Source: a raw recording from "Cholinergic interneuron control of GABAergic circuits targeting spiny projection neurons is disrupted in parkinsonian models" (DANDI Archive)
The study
Cholinergic interneurons release acetylcholine in the striatum, where it acts on GABAergic interneurons that regulate spiny projection neurons. The authors study this circuit in brain slices from healthy mice and mouse models of Parkinson's disease.

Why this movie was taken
It is one of many repeated trials measuring electrically evoked acetylcholine release in control and Parkinson's-model mice; it was not chosen for what it shows. This is a Parkinson's-model mouse (C57BL/6 male; keywords list dopamine depletion), mouse 2, slice 1, field 3, trial 3, in a live 280 µm sagittal slice. Two-photon imaging (920 nm) shows GRAB-ACh3.0, a membrane sensor that brightens when it binds extracellular acetylcholine. Left: fluorescence, fixed contrast. Right: dF/F against the 3 s before the pulse, from -20% (black) to +150% (white). The field is a disc 50 µm across; the black corners and central dot are unscanned. There are 193 frames over 9.864 s, about 0.05 s apart. One electrical pulse is logged at 4.95 s, from a bipolar electrode outside the field. Frames are smoothed over three time points and in space, so very fast or fine changes are blurred; flicker is photon noise. Motion and bleaching are uncorrected. No structures are labelled.

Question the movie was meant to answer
Does the acetylcholine signal change around a single electrical pulse in this field, and if so when, where, by how much and for how long?

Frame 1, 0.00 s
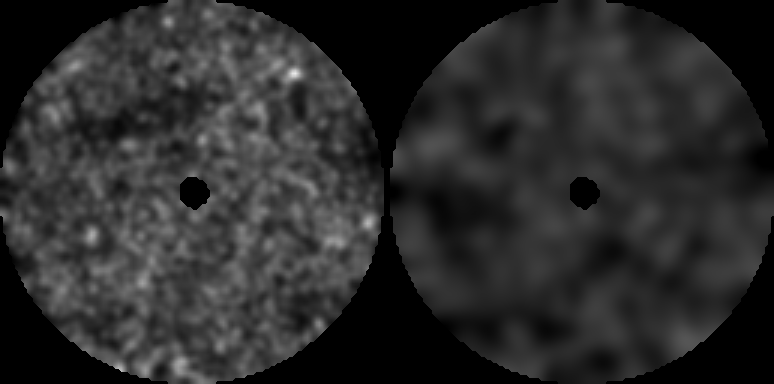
This patch of striatal neuropil is at rest, waiting for the pulse. Cholinergic interneurons make up only about 1-2% of striatal cells, but their dense axons supply most of the local acetylcholine (PMC4204445). Other slice work shows that they fire spontaneously, while acetylcholinesterase rapidly breaks down what they release and muscarinic autoreceptors restrain further release. Dopamine normally acts on these cells partly through D2 receptors; after a 6-OHDA lesion their spontaneous rate in slices fell from about 2.6 to 1.7 Hz (PMC7380940), so dopamine depletion may alter both tonic and evoked release.

GRAB-ACh3.0, built on a muscarinic receptor, reports the transmitter reaching the membranes that carry it. Its fine, mottled fluorescence across the disc fits sensor spread over many thin processes; the dim band near one side of the field is probably a soma, vessel or fibre bundle with little sensor, though none is labelled. The dF/F map starts about 8% above the reference level, evenly from centre to rim, so no release site stands out. Fresh sensor not yet bleached by the laser would give such an even excess; higher ambient acetylcholine would too. A steady tonic level would be absorbed into the baseline and cannot be read here.

The pulse at 4.95 s will test how much acetylcholine the local axons release when driven synchronously, and how quickly it is cleared. It may also recruit other axons that modulate that release.

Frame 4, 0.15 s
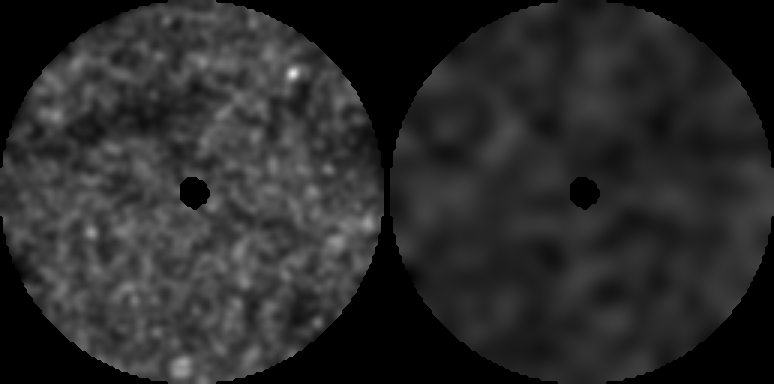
The neuropil remains at rest, and no acetylcholine release is detectable over these 0.15 s. GRAB-ACh3.0 slips from about 8% to 7% above its reference level, nearly alike in the middle and at the rim, as bleaching sensor would. The weak dF/F patches rearrange from one frame to the next without growing or spreading from a fixed point, as photon noise would. The sensor-poor band and the few bright puncta, by contrast, hold their places, so they reflect tissue structure or uneven sensor expression, and the slice is steady.

The lack of a field-wide rise argues against a large synchronized discharge of the local cholinergic axons in this window. It does not show that they are silent: scattered spontaneous release from single varicosities, quickly hydrolysed by acetylcholinesterase, would probably be lost in the noise at this smoothing.

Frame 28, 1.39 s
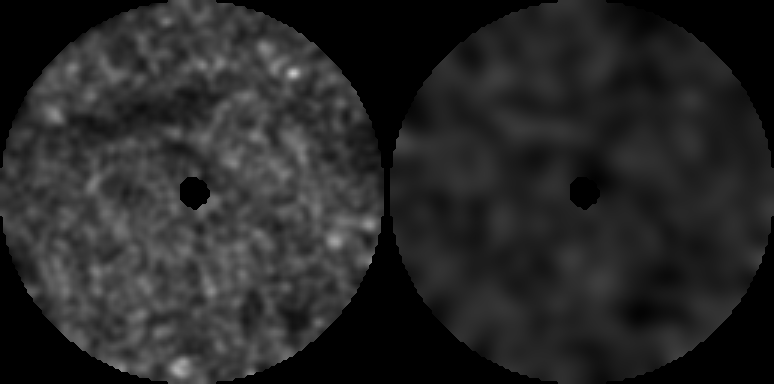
The neuropil stayed at rest through 1.39 s, with no sign of acetylcholine release and no site that brightened and persisted. GRAB-ACh3.0 did not stay flat, however: it sank evenly, from about 7% to 3% above its reference level. Loss at the same pace from centre to rim is what laser bleaching of the sensor would give. A falling ambient acetylcholine level cannot be told apart here, but it would have to fall equally everywhere.

The faint rises and dips in dF/F last no longer than one sampled moment to the next and reappear elsewhere, including near the rim, so they are no larger than photon noise. In other slice work, cholinergic interneurons fire spontaneously at about 2-3 Hz, and at 1.7 Hz after dopamine lesion (PMC7380940), so some local axons probably spiked during this second. If they did, their release was too sparse, too unsynchronized or too quickly hydrolysed to lift the signal across this 50 µm patch. The alternative, that these axons are silent, cannot be excluded. The sensor-poor band and bright puncta keep their places.

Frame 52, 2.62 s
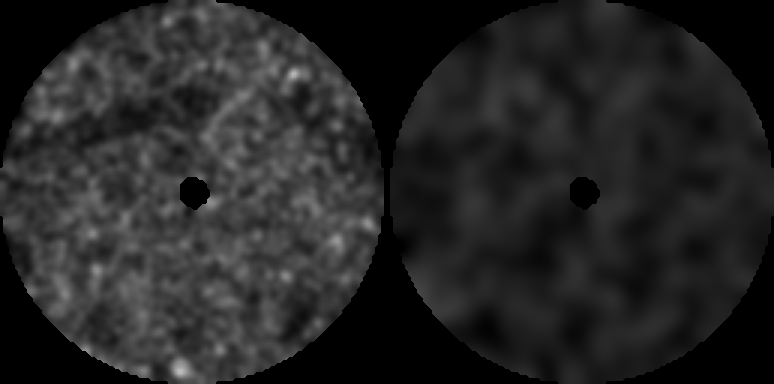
The neuropil is still at rest at 2.62 s, and acetylcholine at the sensor-bearing membranes shows no field-wide or lasting local rise. The faint dF/F patches left of the centre re-form in different places from one moment to the next, as photon noise would, whereas a repeatedly active varicosity should brighten the same spot.

GRAB-ACh3.0 has meanwhile settled. It fell about 7 points in all from the opening to 2.6 s, steeply at first and then hardly at all, evenly across the field. That curve fits a pool of sensor that bleaches early and then stabilises better than any event in the axons, although a slow decline in ambient acetylcholine is not excluded.

The tissue has now entered the 3 s baseline window, which opens at about 1.95 s, so from here to the pulse dF/F averages near zero by construction. Release and hydrolysis in steady balance would look like this, but so would very low tonic release.

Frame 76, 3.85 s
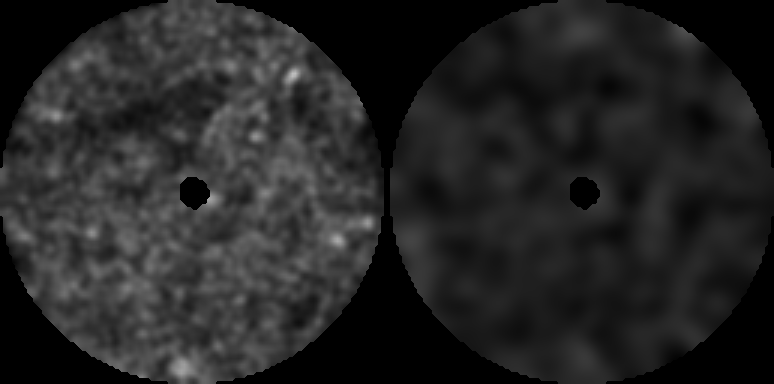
The neuropil stays at rest through 3.85 s, about 1.1 s before the pulse, and acetylcholine shows no detectable field-wide or sustained local rise. The faint dF/F patches left of the centre still re-form from sample to sample, with no spot brightening and then decaying in place. The sensor-poor band and the steadier puncta keep their positions, so the same tissue remains in focus.

Although this stretch lies inside the baseline window, that fixes only the average at zero; a spontaneous burst of release would still stand out. In other work, GRAB-ACh3.0 rises within about a tenth of a second but decays more slowly, so a large synchronous release should leave a tail across several samples. None appears, which argues against spontaneous population bursts here. Sparse single-axon release balanced by hydrolysis remains possible, as does near-silence of the cholinergic axons.

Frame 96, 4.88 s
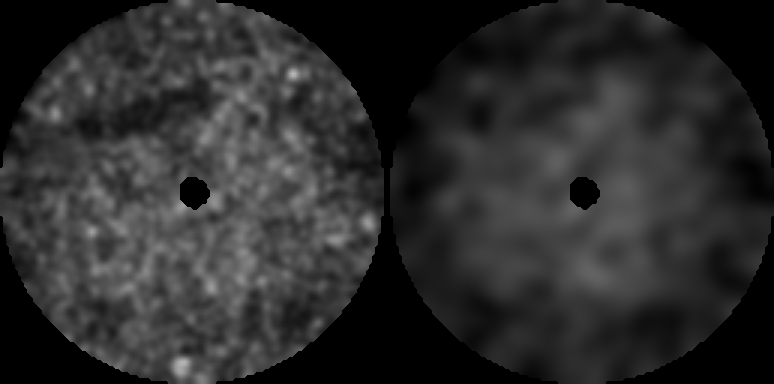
Acetylcholine release has probably just begun: GRAB-ACh3.0 brightens across the inner neuropil to roughly 30% dF/F, after staying near baseline through 4.83 s. The rise is far broader than earlier flicker and has no single release site, fitting near-simultaneous discharge of many cholinergic varicosities rather than spread from one axon.

The label precedes the 4.95 s pulse by about 0.07 s, but three-point smoothing draws the next sample, which straddles the pulse, into this one. Evoked release therefore explains it best, though a spontaneous burst cannot be strictly excluded from this sample. Averaging with pre-pulse samples also understates the true amplitude.

The signal declines smoothly outward, from about 30% beside the core to zero at the rim, yet this probably does not mean that release is confined to the centre. The disc with an unscanned core suggests a spiral scan; if it ran inward, the rim would have been sampled before the pulse and the centre after. The sensor-poor band has shifted by less than 0.1 µm, too little to make tissue movement the cause.

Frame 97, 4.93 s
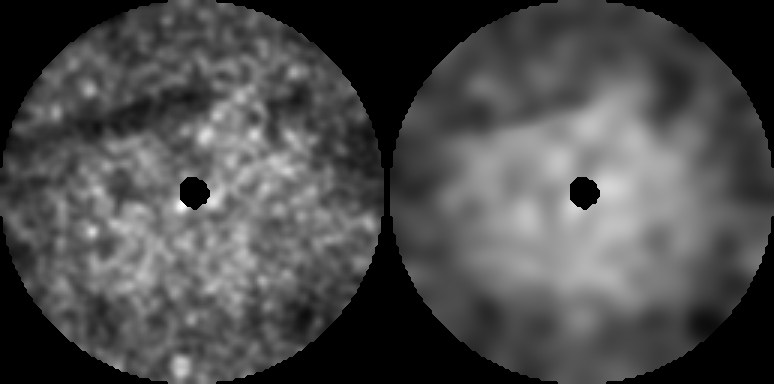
Cholinergic axons throughout this patch have evidently released acetylcholine together: GRAB-ACh3.0 in the inner neuropil climbs from roughly 30% to about 90% dF/F in 0.05 s, confirming the onset suggested earlier. Its timing around the 4.95 s pulse favours evoked release, probably from direct axonal excitation and calcium-triggered vesicle fusion. The step is larger than the one before, so sensor occupancy is probably still climbing; smoothing still mixes in pre-pulse signal.

The tissue itself also jolts: its puncta and the sensor-poor band shift together by about 0.3 µm, as the pulse arrives. So small a slide cannot cause a field-wide near-doubling, but it can distort dF/F where fluorescence changes steeply. Small patches near the centre that reach perhaps 110-120% therefore cannot be called release sites. The response is lower along the sensor-poor band, about 46% against 57% just beside it; because dF/F already divides by baseline, few membranes alone should not produce that gap.

The rim now reaches about 20-30%, close to what the centre showed one sample earlier. That supports the inward-scan explanation over outward diffusion, though genuinely weaker release there remains possible until the rim catches up or fails to.

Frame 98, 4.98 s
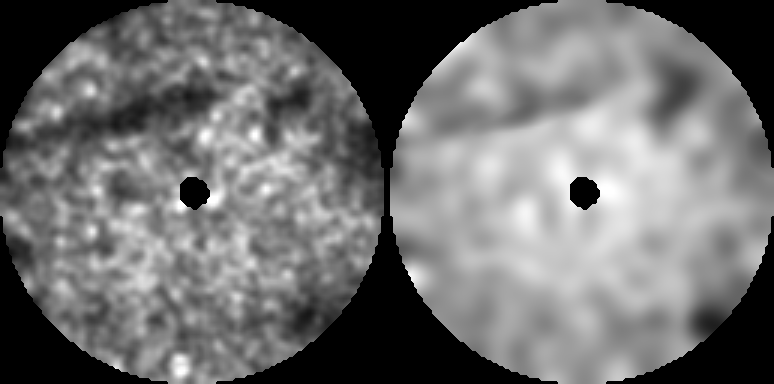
Acetylcholine now occupies the sensor across nearly the whole patch, so the evoked release reached the rim as well as the centre. GRAB-ACh3.0 climbs to about 120% dF/F in the inner neuropil and to about 75-80% near the rim. The centre gained less than half its previous step, so sensor binding there is probably nearing its peak. Temporal smoothing has stretched the rise; allowing for it, the central peak was probably nearer 130% and the release faster.

The rim rose by about 50 points and is not far below the centre's previous level. This further weakens the idea of much weaker release there and fits a scan delay better than slow outward diffusion.

The displacement has reached about 0.4 µm, with the whole field sliding one way. The sensor-poor band responds at about 81% against 98% beside it. Two small patches on the opposite side lag far more. They lie on bright puncta beside dark gaps, so lack of sensor fluorescence does not explain them: fluorescence there may be insensitive to acetylcholine, as autofluorescence or internal sensor would be, or the dark gaps may have moved across. No sign of clearance is visible yet.

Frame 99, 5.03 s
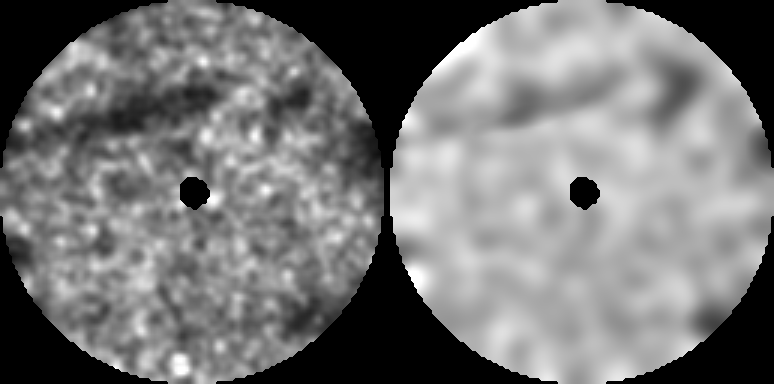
Acetylcholine is already being cleared from the inner neuropil while the rim reaches its full response. Near the centre, GRAB-ACh3.0 falls from about 120% to 105% dF/F, a broad drop rather than flicker at single spots, while the rim climbs to about 98-100%. Acetylcholinesterase probably now outpaces any remaining release, with the sensor's own unbinding limiting how quickly the signal can follow. The centre's peak thus came within about 0.05 s of the pulse, and smoothing has probably lowered it.

The rim's catch-up makes substantially weaker release there unlikely: centre, middle and rim now agree within about 10 points. An inward scan, sampling rim before centre, explains the delay; outward diffusion is not needed.

The tissue stays displaced by about 0.4 µm. The sensor-poor band (about 86%, against about 100% beside it) and the two lagging patches remain lower, while two spots at the rim stand roughly 35 points above the field. The rim spots could be stronger local release, but displacement can also bring brighter tissue into the edge of the scan.

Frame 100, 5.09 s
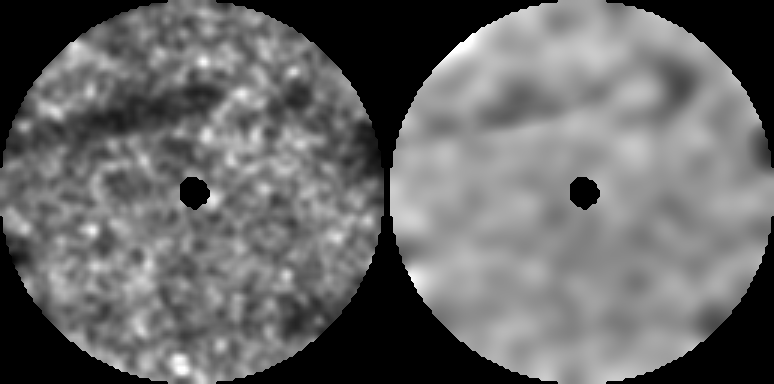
Clearance now dominates across the whole patch, and release evoked by the pulse is no longer keeping sensor occupancy up. GRAB-ACh3.0 falls by about 17-23 points in the inner and middle neuropil, to about 80% dF/F, and the rim has also turned downward, to about 83-86%. The centre's second consecutive drop is larger than its first and occurs nearly everywhere at once, as expected if acetylcholinesterase acts locally throughout the neuropil rather than transmitter draining from one side. In other striatal slices, inhibiting this enzyme prolongs the GRAB-ACh3.0 decay without raising its single-pulse peak (PMC13449880).

The rim's lead of a few points fits earlier sampling within each scan; slower clearance there is possible but not needed.

Free acetylcholine has probably fallen further than the signal shows, because the sensor must unbind before it dims. No renewed rise appears, so there is no sign of a second volley of release so far. The sensor-poor band stays lower, and the tissue remains displaced by about 0.4 µm.

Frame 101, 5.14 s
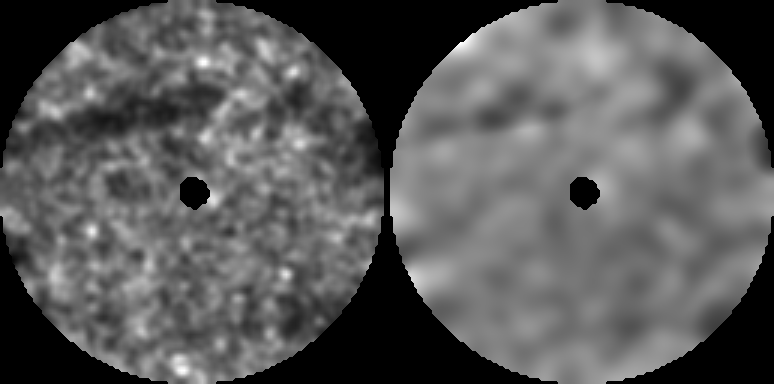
Acetylcholine clearance continues across the whole patch. GRAB-ACh3.0 falls by another 16-17 points in the inner and middle neuropil, to roughly 62-65% dF/F, and the rim drops to about 64-68%. The centre's step is smaller than the previous one but a similar fraction of what remained, as a roughly exponential decay would give, with a time constant near 0.2 s if it holds. Sensor unbinding probably contributes to that rate, so hydrolysis by acetylcholinesterase may be faster than the signal suggests.

The gap between rim and centre is narrowing as the slope flattens, which fits the scan-delay explanation better than slower clearance at the rim. Two spots at the very edge still stand 30-35 points above the field; they could be local release or retention, but the tissue is still displaced by about 0.4 µm, and edge sampling after such a slide is at least as likely. The neuropil shows no second rise, so a single volley still accounts for the response, and slightly more than half of the central peak remains.

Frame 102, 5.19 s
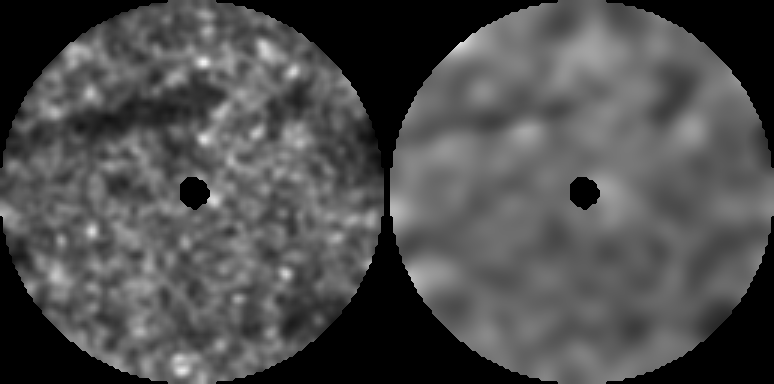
Acetylcholine clearance continues at about the rate predicted earlier. GRAB-ACh3.0 falls to about 53% dF/F in the innermost neuropil and 48-52% elsewhere, close to what a time constant near 0.2 s would give. Less than half of the central peak now remains, about 0.2 s after it.

The decline is again broad, with no front moving in from one side, which favours local hydrolysis by acetylcholinesterase, its visible rate probably still shaped by sensor unbinding. The neuropil just beside the unscanned core and several small patches, some at the rim, stay brighter than their surroundings. The patch at the lower edge of the sensor-poor band has risen relative to the field, from level with it at 5.03 s to some 30 points above. A site that merely released more should have stood out at the peak; the tissue's 0.4 µm slide, which carries brighter neuropil across the band's steep edge, explains part of this better. No second rise appears, so sustained or repeated population release is still not needed.

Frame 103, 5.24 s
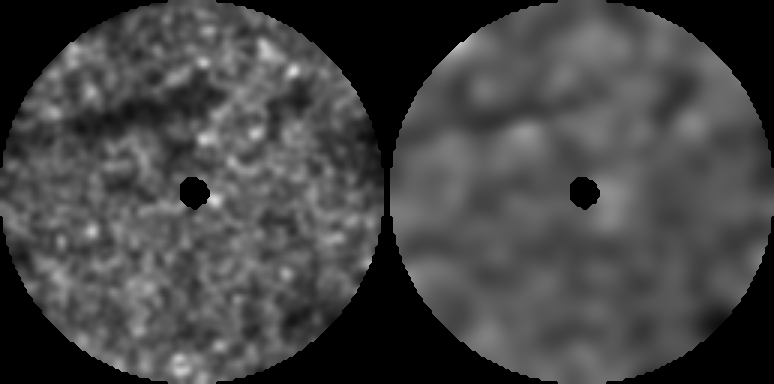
Acetylcholine clearance continues but is slowing in absolute terms as less sensor remains occupied. GRAB-ACh3.0 falls another 11 points or so across most of the neuropil, to roughly 38-42% dF/F, leaving about a third of the recorded peak. That is close to what a time constant near 0.2 s predicts, so a single volley followed by acetylcholinesterase hydrolysis, filtered through sensor unbinding, still suffices.

Small patches are now separating. The bright spot on the left rim has begun to drop towards the field, from about 35 to 20 points above it, so it gives little support for lasting local release. The patch beneath the sensor-poor band and the one beside the unscanned core stand about 30 points above the field. The first lies on a steep brightness edge in tissue displaced by about 0.35 µm, and sliding explains roughly half of its excess. The second is not explained by that slide; slower local clearance, uneven sensor response or edge sampling could each produce it. Neither the rim nor the centre shows renewed release.

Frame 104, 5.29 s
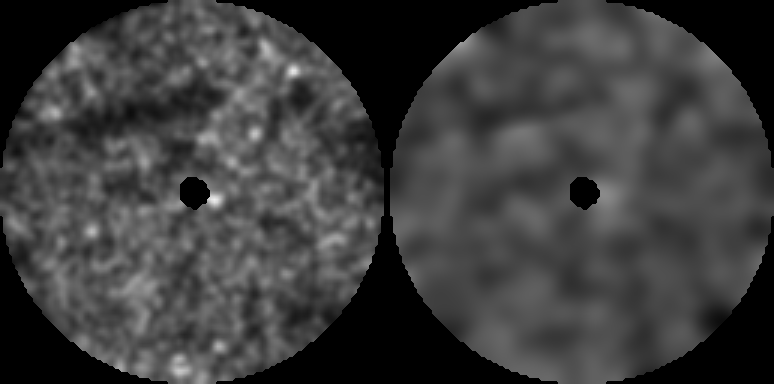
Acetylcholine clearance is now well into its tail. GRAB-ACh3.0 falls another 8-10 points across most of the neuropil, to roughly 29-34% dF/F, leaving about a quarter to a third of the recorded peak. The steps keep shrinking with the remaining signal, so one volley followed by acetylcholinesterase hydrolysis and sensor unbinding still fits, with a time constant near 0.2 s. A slower second phase across the field is not evident.

The patch beneath the sensor-poor band falls faster than the field and loses about a third of its excess, so it does not support continuing local release; it was never a larger initial response either, since it matched the field at the peak. The patch beside the unscanned core is the exception: it still stands about 30 points up, so acetylcholine may be clearing more slowly there, although sampling at that edge could also explain it. The upper-left edge spot is dimming with its surroundings. The sensor-poor band, at about 25%, remains a few points below its neighbours, and the tissue is still displaced by about 0.3 µm.

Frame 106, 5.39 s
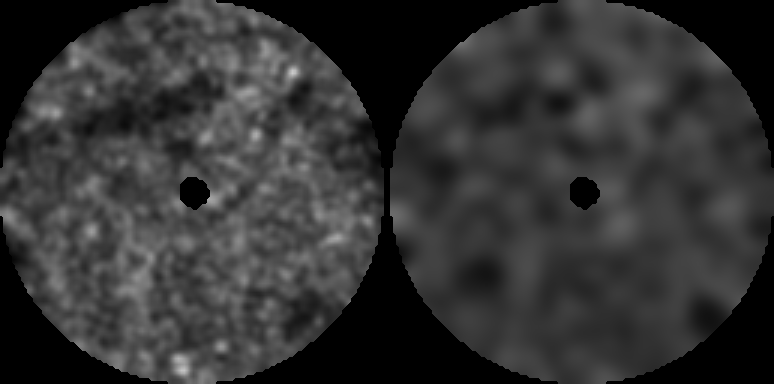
Acetylcholine is nearing its pre-pulse level, and clearance keeps the same pace. GRAB-ACh3.0 falls across most of the neuropil to roughly 17-20% dF/F in 0.1 s, leaving around a sixth of the recorded peak. A time constant near 0.2 s predicts about that, so one volley, hydrolysis by acetylcholinesterase and sensor unbinding remain sufficient, and no slow second phase has emerged across the field.

The patch beneath the sensor-poor band has merged into its surroundings although the tissue is still displaced by about 0.3 µm, so noise as well as sliding must have contributed to it; it does not support prolonged local release. The patch beside the unscanned core has dropped to about 12 points above the field, near the limit of its fluctuations. A spot in the lower-left neuropil sits slightly below baseline, some 20 points under the field, and has been low for several samples; faster local clearance is possible, but so small a spot in displaced tissue is weak evidence. No renewed release appears.

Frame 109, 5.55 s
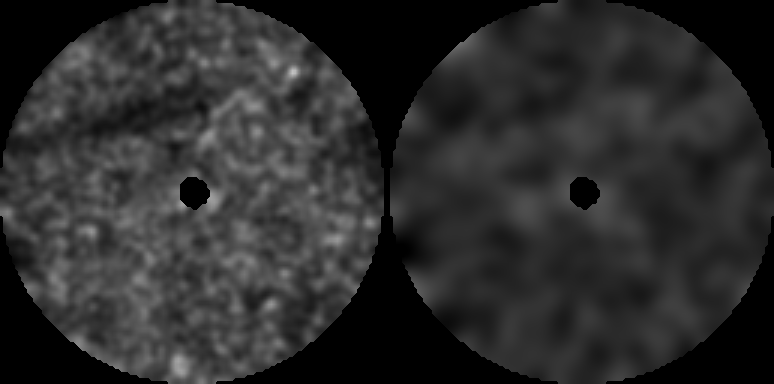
Acetylcholine has almost returned to its pre-pulse level, and clearance is now in its last, shallow stretch. GRAB-ACh3.0 falls across most of the neuropil to roughly 8-9% dF/F in 0.16 s, about a tenth of the recorded peak, and to about 14% in the innermost zone. The field value is near what a time constant of 0.2 s predicts. No slower component is resolved across the field.

The neuropil beside the unscanned core is the one place that lags: it stood about 24 points above the field at 5.50 s and still stands about 19 above it. Its decay fits a time constant nearer 0.3 s. Residual release, slower clearance or sampling at the core's edge could each cause this, and one trial cannot choose. The lower-left spot has nearly blended back into its surroundings, so it marks no lasting difference in hydrolysis. The upper-left edge spot stays about 15 points up. Its baseline is not dim, so noise in a weak denominator does not explain it; displaced tissue at the scan edge, still about 0.3 µm out of place, probably does. No second population release appears.

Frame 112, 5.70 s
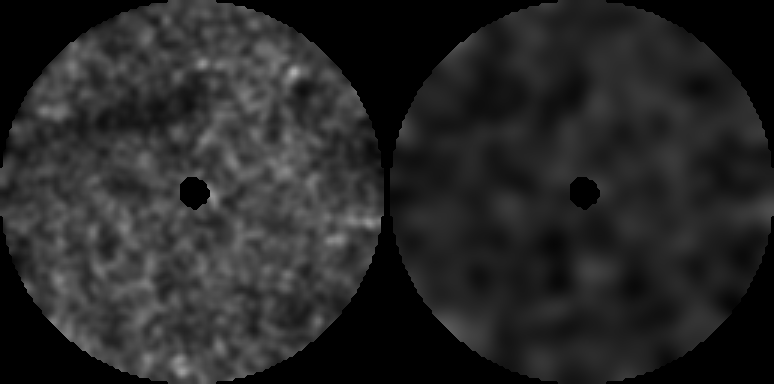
Acetylcholine is now close to its pre-pulse level, about 0.75 s after the pulse. GRAB-ACh3.0 slips to about 2-4% dF/F across the neuropil, with patches on either side of zero. A time constant near 0.2 s predicts about 4%, so no slower component is needed across the field, although a residue of a few percent would be hidden by slow drift and photon noise. One synchronous volley, followed by acetylcholinesterase hydrolysis and sensor unbinding, still accounts for the whole transient. The lagging neuropil beside the unscanned core has also come down to the field's level, so whatever held acetylcholine or signal there lasted well under a second.

The upper-left edge spot has largely faded, while new weak spots appear at the lower-left and right rim. Such turnover favours noisy edge sampling over continuing release. The neuropil shows no broad rebound and no lasting dip below baseline, so neither a second population discharge nor a pause in tonic release is detectable so far. The tissue has not recovered as quickly as the signal: it is still about 0.25-0.3 µm out of place.

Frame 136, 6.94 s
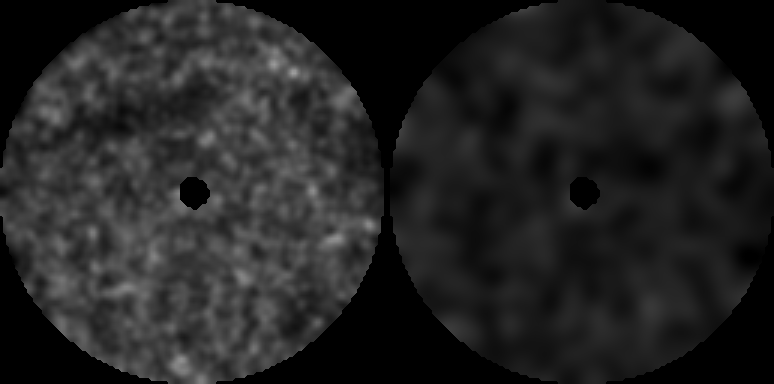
Acetylcholine has settled back to its pre-pulse level and shows no renewed rise from about 5.9 s to 6.94 s, up to 2 s after the pulse. GRAB-ACh3.0 crosses zero dF/F at about 6.0 s and then lies 1-2% below it, so the small residue left at 5.70 s has cleared. No slow component lasting seconds is resolved, and acetylcholinesterase has apparently kept pace with whatever these axons now release.

The axons produce no visible second population discharge. Cholinergic interneurons can pause after synchronous excitation, partly through D2 receptors, but the shallow sag is even across the field and continues the slow decline already seen before the pulse, so bleaching explains it as well as a pause would. That does not rule out a pause: if tonic acetylcholine is low, silencing the axons would barely dim the sensor.

The weak rim spots seen at 5.70 s have not held steady, and the new one at the upper-right rim is similarly faint, as noise would be. The tissue is creeping back from its pulse-evoked shift, from about 0.25 to 0.14 µm. The chemical signal returned several times faster than the tissue did, so the recovery is not simply the field sliding back.

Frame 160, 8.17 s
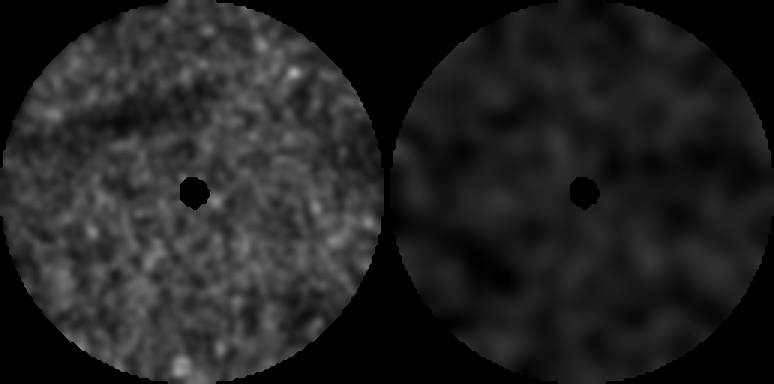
Acetylcholine stays near its pre-pulse level from 6.94 to 8.17 s, now more than 3 s after the pulse, and the neuropil shows no new release. GRAB-ACh3.0 lies about 3% below zero dF/F, evenly from centre to rim; bleaching could account for so small and uniform an offset. A faint, broad patch left of the centre at 7.55 s is gone by 7.76 s, and the weak spot at the upper-right rim comes and goes, so neither supports lasting local release.

With a decay near 0.2 s, a population release like the evoked one would have left a visible tail, so the cholinergic axons probably produced no synchronous rebound here. Release and acetylcholinesterase hydrolysis appear to be back in their earlier balance. Whether sparse tonic firing has resumed or the axons are nearly silent remains unresolved, because both would look flat at this noise level. The tissue is still returning to place, with its shift down to about 0.1 µm.

